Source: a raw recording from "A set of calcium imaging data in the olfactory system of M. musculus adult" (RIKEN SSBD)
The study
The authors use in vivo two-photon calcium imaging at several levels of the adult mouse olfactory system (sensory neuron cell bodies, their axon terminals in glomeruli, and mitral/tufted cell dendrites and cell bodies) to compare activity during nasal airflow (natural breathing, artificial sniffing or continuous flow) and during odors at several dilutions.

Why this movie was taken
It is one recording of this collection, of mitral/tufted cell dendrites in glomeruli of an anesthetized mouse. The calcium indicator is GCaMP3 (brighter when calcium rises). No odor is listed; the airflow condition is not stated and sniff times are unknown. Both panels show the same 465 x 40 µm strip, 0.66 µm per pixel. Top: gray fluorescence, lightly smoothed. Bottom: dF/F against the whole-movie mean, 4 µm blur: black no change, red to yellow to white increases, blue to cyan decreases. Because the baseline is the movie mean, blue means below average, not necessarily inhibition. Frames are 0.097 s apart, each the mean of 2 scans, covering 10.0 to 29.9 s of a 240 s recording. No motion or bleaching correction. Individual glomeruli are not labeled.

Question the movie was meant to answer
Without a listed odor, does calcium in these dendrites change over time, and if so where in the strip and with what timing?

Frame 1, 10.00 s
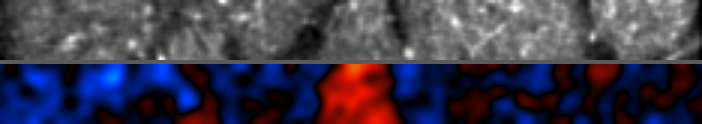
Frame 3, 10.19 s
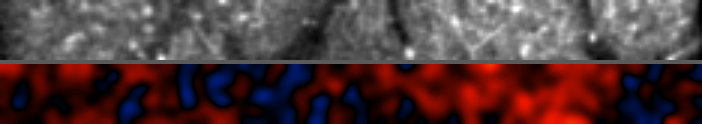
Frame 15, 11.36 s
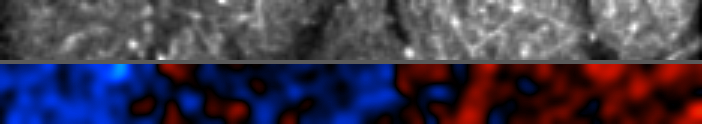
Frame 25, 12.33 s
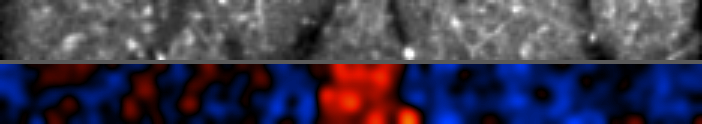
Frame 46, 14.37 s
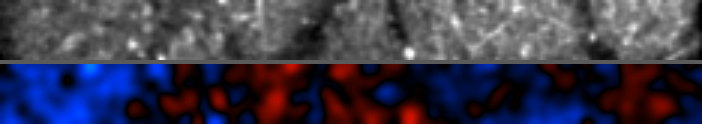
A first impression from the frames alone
Each glomerular territory keeps its own fixed delay within one shared rhythm near 3.1 per second. Seen: tuft calcium alternates about three times a second. Relative to far-left crests, far-right crests come about 70 ms earlier, large-right about 25 ms earlier and middle about 75 ms later, and this order holds through the movie. Phase is nearly uniform inside the main territories and steps at the gaps. Known: airflow can drive sensory neurons without odor, and the rate fits breathing under anesthesia. Inference: receptor-specific mechanical sensitivity, or a different mix of mitral and tufted tufts, may give each glomerulus its own phase, so plain airflow would already be encoded as a timing pattern. Main rival: frames 0.097 s apart cannot separate 3.1 per second from a heartbeat near 7 per second, which would reverse the apparent order. GCaMP3 would strongly damp a real 7 per second calcium signal, so that rival would probably be movement or blood volume.

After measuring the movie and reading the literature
Neighboring glomeruli follow a shared rhythm with offsets
In one 20-second recording with no odor listed, calcium in seven neighboring regions of a mouse's smell center rises and falls together about three times a second, and the regions fall into five steady timing groups spread over about 130 ms; breathing is the likely but unmeasured driver.

What cannot be tested comes first. There is no airflow or heartbeat trace, no calcium-insensitive channel, no unaveraged scan and no second movie. The link to breathing and every mechanism stay inferred, from one animal and 20 seconds.

Each glomerulus collects input from one receptor type and passes it to tufts of mitral and tufted cells. The first reader proposed that tufts share a rhythm near 3 per second, each territory with its own fixed delay. The rhythm is there in 7 of 7 regions, at 3.076 Hz, 29-176 times neighboring power. It wanders by 171 degrees against a fixed clock and the other regions follow, so it is a shared variable rhythm and not a steady instrument tone.

The delays are real but 'each its own' is too strong. Of 21 region pairs 18 differ; second-left, right strip and large-right share one phase, leaving five groups. Far-right leads far-left by 76 ms and middle lags by 52. The order of the four main territories holds in 6 of 6 blocks and 51 of 61 overlapping cycles; middle is the weak member.

Frames 0.097 s apart cannot alone separate 3.1 Hz from a 7.2 Hz heartbeat. Rows are scanned in turn, however, so phase down the strip can. The pooled advance is +35 degrees per 20 rows; simulation gives +40 for 3.08 Hz and -87 for 7.22 Hz. A slower band supports the assumed scan direction, though it scatters between regions. Third-left is uncertain and middle reversed over its full height, so this rests on the pooled value.

Several measurements go against a purely neural reading. The image shifts sideways by 0.085 pixel with the rhythm, which a motion-free simulation does not produce. Dark gaps are modulated by 2.4-3.3%, and second- and third-left follow image gradient more than brightness. Yet undoing the fitted shift changes no phase by more than 8 degrees, and 29% of line power cannot come from one rigid movement. Movement contributes but is unlikely to set the offsets; depth movement is not excluded.

The rate fits anesthetized breathing, 2-4 Hz. Whether offsets come from receptor mechanics, residual odor or mitral/tufted differences is untested; those cell types do prefer different phases without odor.

The kind of finding is known. The nearest paper I opened, PMC7378796, reports odor-free breathing phases in sensory, tufted and mitral signals. The probable source, Iwata et al. 2017, was not opened; citing papers credit it with mechanosensation-dependent phase coding. What remains new is a measured example and a way to resolve its alias.

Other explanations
1. Heartbeat near 7.2 Hz, aliased by 0.097 s frames. Against: pooled row shift has the opposite sign to simulation (+35 to +38 against -87), assuming top-to-bottom scanning. If bottom-up, 7.2 Hz needs a 14 ms scan; an independent 1.0-2.6 Hz band implies top-to-bottom and 43.7 ms (30.5-56.2), against 32.7 (29.5-36.5) from the line. Reservations: that control scatters by region (-1 to 85 ms), other bands were unusable, and 32.7 ms is shorter than the 48.5 ms scan interval, which I attribute to return time without proof. About 4%.
2. Movement with breathing. For: real lateral shift of 0.085 px (about 0.06 um), line 21.9 times neighbors against 0.8 in a motion-free simulation; gradient correlations in second- and third-left. Against: correction leaves the phases; a single rigid source allows only equal or opposite phases, and 29% of line power lies off any such axis. Depth movement cannot be corrected here. About 6% as main cause; some contribution is likely, most in the weak regions.
3. Blood volume or absorption: no direct test. Up to 6.7% amplitude with steps at borders argues against. About 2%.
4. Mitral/tufted mix or local inhibition instead of receptor-specific timing. For: the two cell types prefer different breathing phases without odor (PMC7378796). Open.
5. Processing. See tried_and_rejected: averaging or filtering cannot make the large offsets.

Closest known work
Nearest opened: PMC7378796, Ackels et al. 2020. Same: odor-free, breathing-locked calcium signals in anesthetized mice with distributions of preferred phase, in sensory glomeruli, tufted and mitral cells. Differs: measured airflow, GCaMP6f, sensory terminals and cell bodies, not neighboring tufts in one strip. What is left as new is only this one-strip example and the row-timing alias test, not a biological principle.
Iwata et al. 2017 (not opened, no PMC id found): same subject and probably these data.
PMC6597857 (opened): clean-air inhalation responses in all bulb cell types but under 10% prevalence; latencies not compared.
PMC6768483 (opened): clean-air timing across sensory glomeruli, not tufts.
PMC13116878 (opened): stable glomerulus-specific basal activity, partly airflow-driven; not phase.
PMC8059884 (opened): glomerulus- and odor-specific latency of glutamate input, with odors.
PMC13330860 (opened): only cites Iwata. PMC12236928 (opened): no match.

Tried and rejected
Could processing make it? Averaging two scans halves the frame rate and creates the 3.1/7.2 Hz ambiguity, but acts equally on all regions and cannot create offsets between them. Row-by-row scanning adds up to about 35 ms within a region, yet all regions average the same rows. Baseline division does not shift phase. The 20 s excerpt prevents any claim about the 240 s. Band-pass filtering smooths over cycles, so cycle counts overstate independence. Hand-drawn borders matter: trimming large-right changed its phase from 35 to 28 degrees.

Corrected: I earlier put the lateral-shift line down to coupling with brightness. A motion-free simulation does not reproduce it in most regions, so the small movement is real. An injected 0.3 px vertical oscillation was recovered.

No result: second harmonics were mostly near noise and rise fractions 0.42-0.57, so waveform shape does not settle the alias. No cycle alternation in middle (autocorrelation 0.48, 0.11, -0.07). Row delays at 0.15-0.6, 0.6-1.2 and 3.5-5 Hz scatter, with both signs. First motion script failed on a library argument.

